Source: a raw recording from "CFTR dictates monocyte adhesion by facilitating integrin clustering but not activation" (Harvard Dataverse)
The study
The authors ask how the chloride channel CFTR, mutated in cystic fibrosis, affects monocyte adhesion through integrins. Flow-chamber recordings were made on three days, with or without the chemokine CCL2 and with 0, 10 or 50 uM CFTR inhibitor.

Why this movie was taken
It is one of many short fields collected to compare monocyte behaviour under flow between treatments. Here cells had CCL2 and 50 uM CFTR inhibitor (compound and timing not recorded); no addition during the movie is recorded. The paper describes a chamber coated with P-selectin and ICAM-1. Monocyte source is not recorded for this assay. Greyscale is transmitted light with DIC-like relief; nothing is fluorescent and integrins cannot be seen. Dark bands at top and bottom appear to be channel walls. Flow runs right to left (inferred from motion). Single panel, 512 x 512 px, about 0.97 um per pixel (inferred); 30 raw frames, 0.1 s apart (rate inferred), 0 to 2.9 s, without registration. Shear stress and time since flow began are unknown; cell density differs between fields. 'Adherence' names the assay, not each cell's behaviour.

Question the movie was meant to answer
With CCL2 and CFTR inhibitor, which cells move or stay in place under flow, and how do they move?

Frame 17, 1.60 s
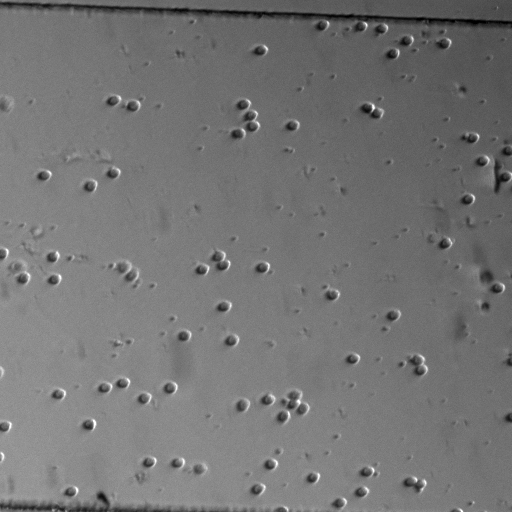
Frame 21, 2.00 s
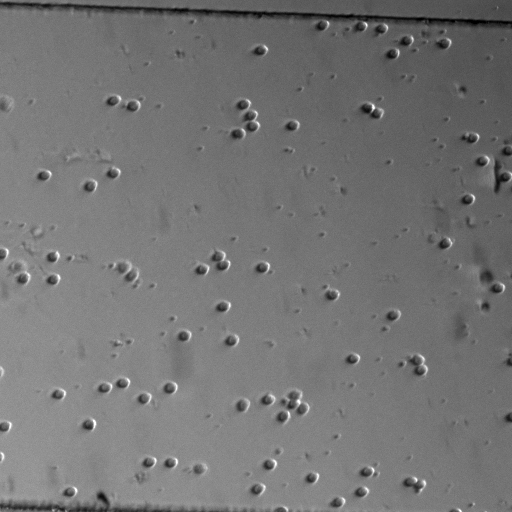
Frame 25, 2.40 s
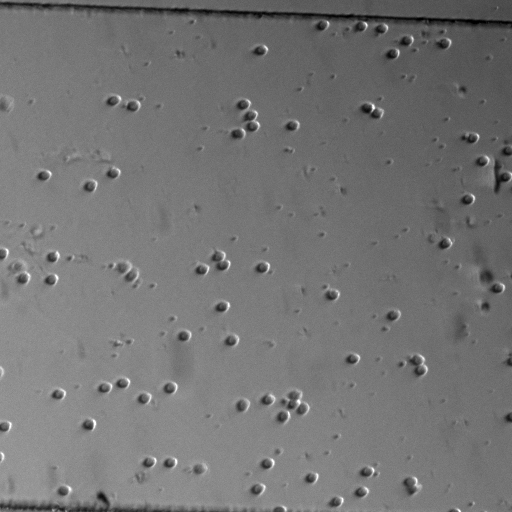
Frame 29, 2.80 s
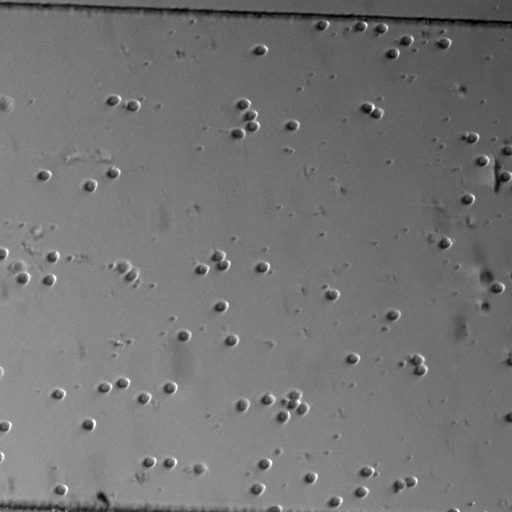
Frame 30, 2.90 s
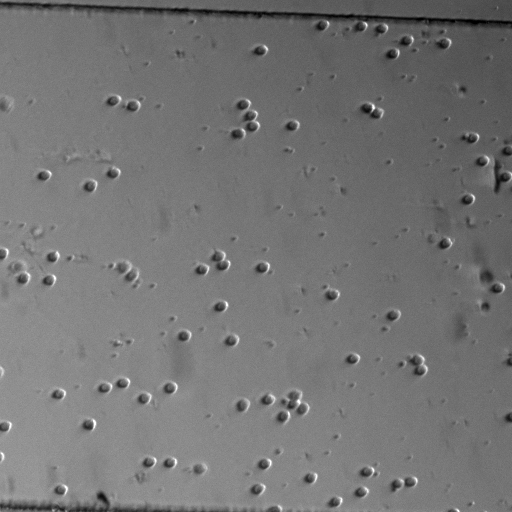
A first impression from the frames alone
A loosened monocyte passes around, or partly over, its fixed partner and slows in its lee. Seen: the upstream member edges toward its neighbour for about 2 s. From 2.3 s it moves around the wall-facing side and ends almost directly downstream, about one cell diameter away, while the partner stays within about a micrometre of its place. It looks blurred beside the partner and sharp again by 2.8 s. Known: L-selectin–PSGL-1 bonds let leukocytes tether to each other. Inference: a cell-cell bond or tether could turn a firmly held monocyte into a pivot that keeps a failing neighbour on the surface. If the blur means lift and not just motion, the cell may have climbed the partner's flank and landed again. Simple flow around an obstacle followed by new P-selectin bonds fits too. The movie ends before the hold is proven.

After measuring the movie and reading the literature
Loosened monocyte slips around a held neighbour
In one pair under flow, a monocyte came loose behind a firmly stuck neighbour, slipped around its side in about half a second and was slowing just downstream when the movie ended; ordinary flow around an obstacle plus brief sticking to the surface can explain it, and a bond between the two cells was not tested.

What could not be tested comes first: no antibody block, focal stack or longer film exists here, so neither a cell-cell bond nor lift can be proven, and the movie ends before the moving cell is held.

The event itself is real, in one pair. Two monocytes sit almost in line with the flow near the lower wall. For 2.2 s the upstream one creeps at a median 1.7 um/s. It then comes loose, moves at 13 to 56 um/s round the wall-facing side for 0.7 s and is slowing (19 um/s) directly downstream, about 14 um away centre to centre. The neighbour moves by no more than a tenth of a pixel and the frame does not drift. It is read in single raw frames, not in a projection.

A cell-cell bond is not required. The path bows by 6 px and returns to its line, as slow viscous flow past an obstacle would give. The 9 other usable jumps found over six movies all fell to about 11 um/s or less in the next step, 8 of them without a cell within 14 px; cells that washed away would be missed, so that count is favourable. A small knob on the cell shows no net in-plane turn although the pair axis swung about 160 degrees, which speaks against a rigid shared patch but not a point tether. Against my reading, this was the longest of 10 jumps (19.9 px; others 2.7-12.9), and contact-like distance was kept during most of the turn. Shielding by the partner is also possible: 3 of 4 other measurable passes were slightly slower downstream.

Lift is weaker than I first judged. In frame 29 the bright rim is dimmer than motion blur predicts (159 against 205), and cells landing elsewhere regain theirs within one to two frames. But the dark side stayed dark, while a suspected lifted cell in field 1 lost both sides. The partner's shadow overlapping the rim could do this.

Slow passes round fixed neighbours occur in 3 of 5 other movies (6 events), two of them vehicle fields; the fast swing in 0 of 5. Nothing ties it to CCL2 or the inhibitor.

The nearest paper I opened, PMC6527602, already reports monocyte secondary tethering on adherent leukocytes; downstream catching of tumour cells by neutrophils and jumps after tether breaks are also in print. The source paper could not be read; its abstract mentions no such pairs. What remains new is one filmed example of known ingredients.

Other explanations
1) Cell-cell bond or tether acting as a pivot, about 20%. For: distance stayed 8-14.5 px and speed fell as the cell came directly downstream; monocyte secondary tethering is known. Against: no net turn of the knob (a rigid shared patch should turn it), distance still growing, no strand seen. A point tether or sliding contact is not excluded. 2) Slowing from the shielded wake alone, about 15%. For: of the 4 other passes with speeds on both sides, 3 were a little slower downstream (4.7 to 3.5, 4.1 to 2.8, 8.1 to 7.7 um/s) and 1 was not (3.0 to 3.2); drag is lower beside another cell. Against: differences near the tracker's resolution; in this pair the coarse mean rose from 4.4 to 31.7 um/s because the release lies downstream of the split. These three exclude each other as the main cause of slowing. Separate: lift onto the partner's flank, about 30%. For: the frame-29 rim is dimmer than motion blur predicts. Against: the dark side stayed dark (36), whereas the suspected lifted cell in field 1 lost both sides (about 210/67-91 from 239/43); the partner's own shadow can cancel the mover's bright rim where they overlap. Artefact by drift or splice: excluded.

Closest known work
Nearest: PMC6527602 (opened), a review stating that L-selectin/PSGL-1 mediates monocyte secondary tethering and rolling on adherent leukocytes; same cells and contact under flow, but bystander cells interacting with adherent ones, not a surface-held neighbour that loosens and swings round. PMC3281875 (opened): moving tumour cells tend to be caught on the downstream side of an adherent neutrophil, with lower drag when cells touch; same geometry, different cells. PMC4928115 (opened): tether breaks give forward microjumps in neutrophils on P-selectin; no neighbour. PMC8230032 (opened): tether review. PMC13685610 (opened): related study, no such event in passages read. Left as new: one filmed example of release, swing and slowing round a fixed partner; no new mechanism.

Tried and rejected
Drift, duplicates, splice: none. Partner dragged along: no. Blur wholly from motion: does not fit frame 29, but shadow overlap may; lift probability lowered from 50% to 30%. My earlier 'no consistent lee slowing' was too strong: 3 of 4 other passes with both speeds slowed slightly. One automatic 'pass' at 80,505 is a wall mark and two field-1 passes started almost level, so they give no upstream speed. Two field-3 'jumps' on the wall at y 497 are mislinked tracks and were dropped, leaving 10 of 12. Treatment effect not tested: one event, unequal density, unknown shear. Projection or excerpting: the maximum-minus-minimum image only located movers; the event is read in single raw frames. The 2.9 s clip does cut off the outcome, 2D imaging merges height with overlap, and 0.1 s frames smear fast steps.

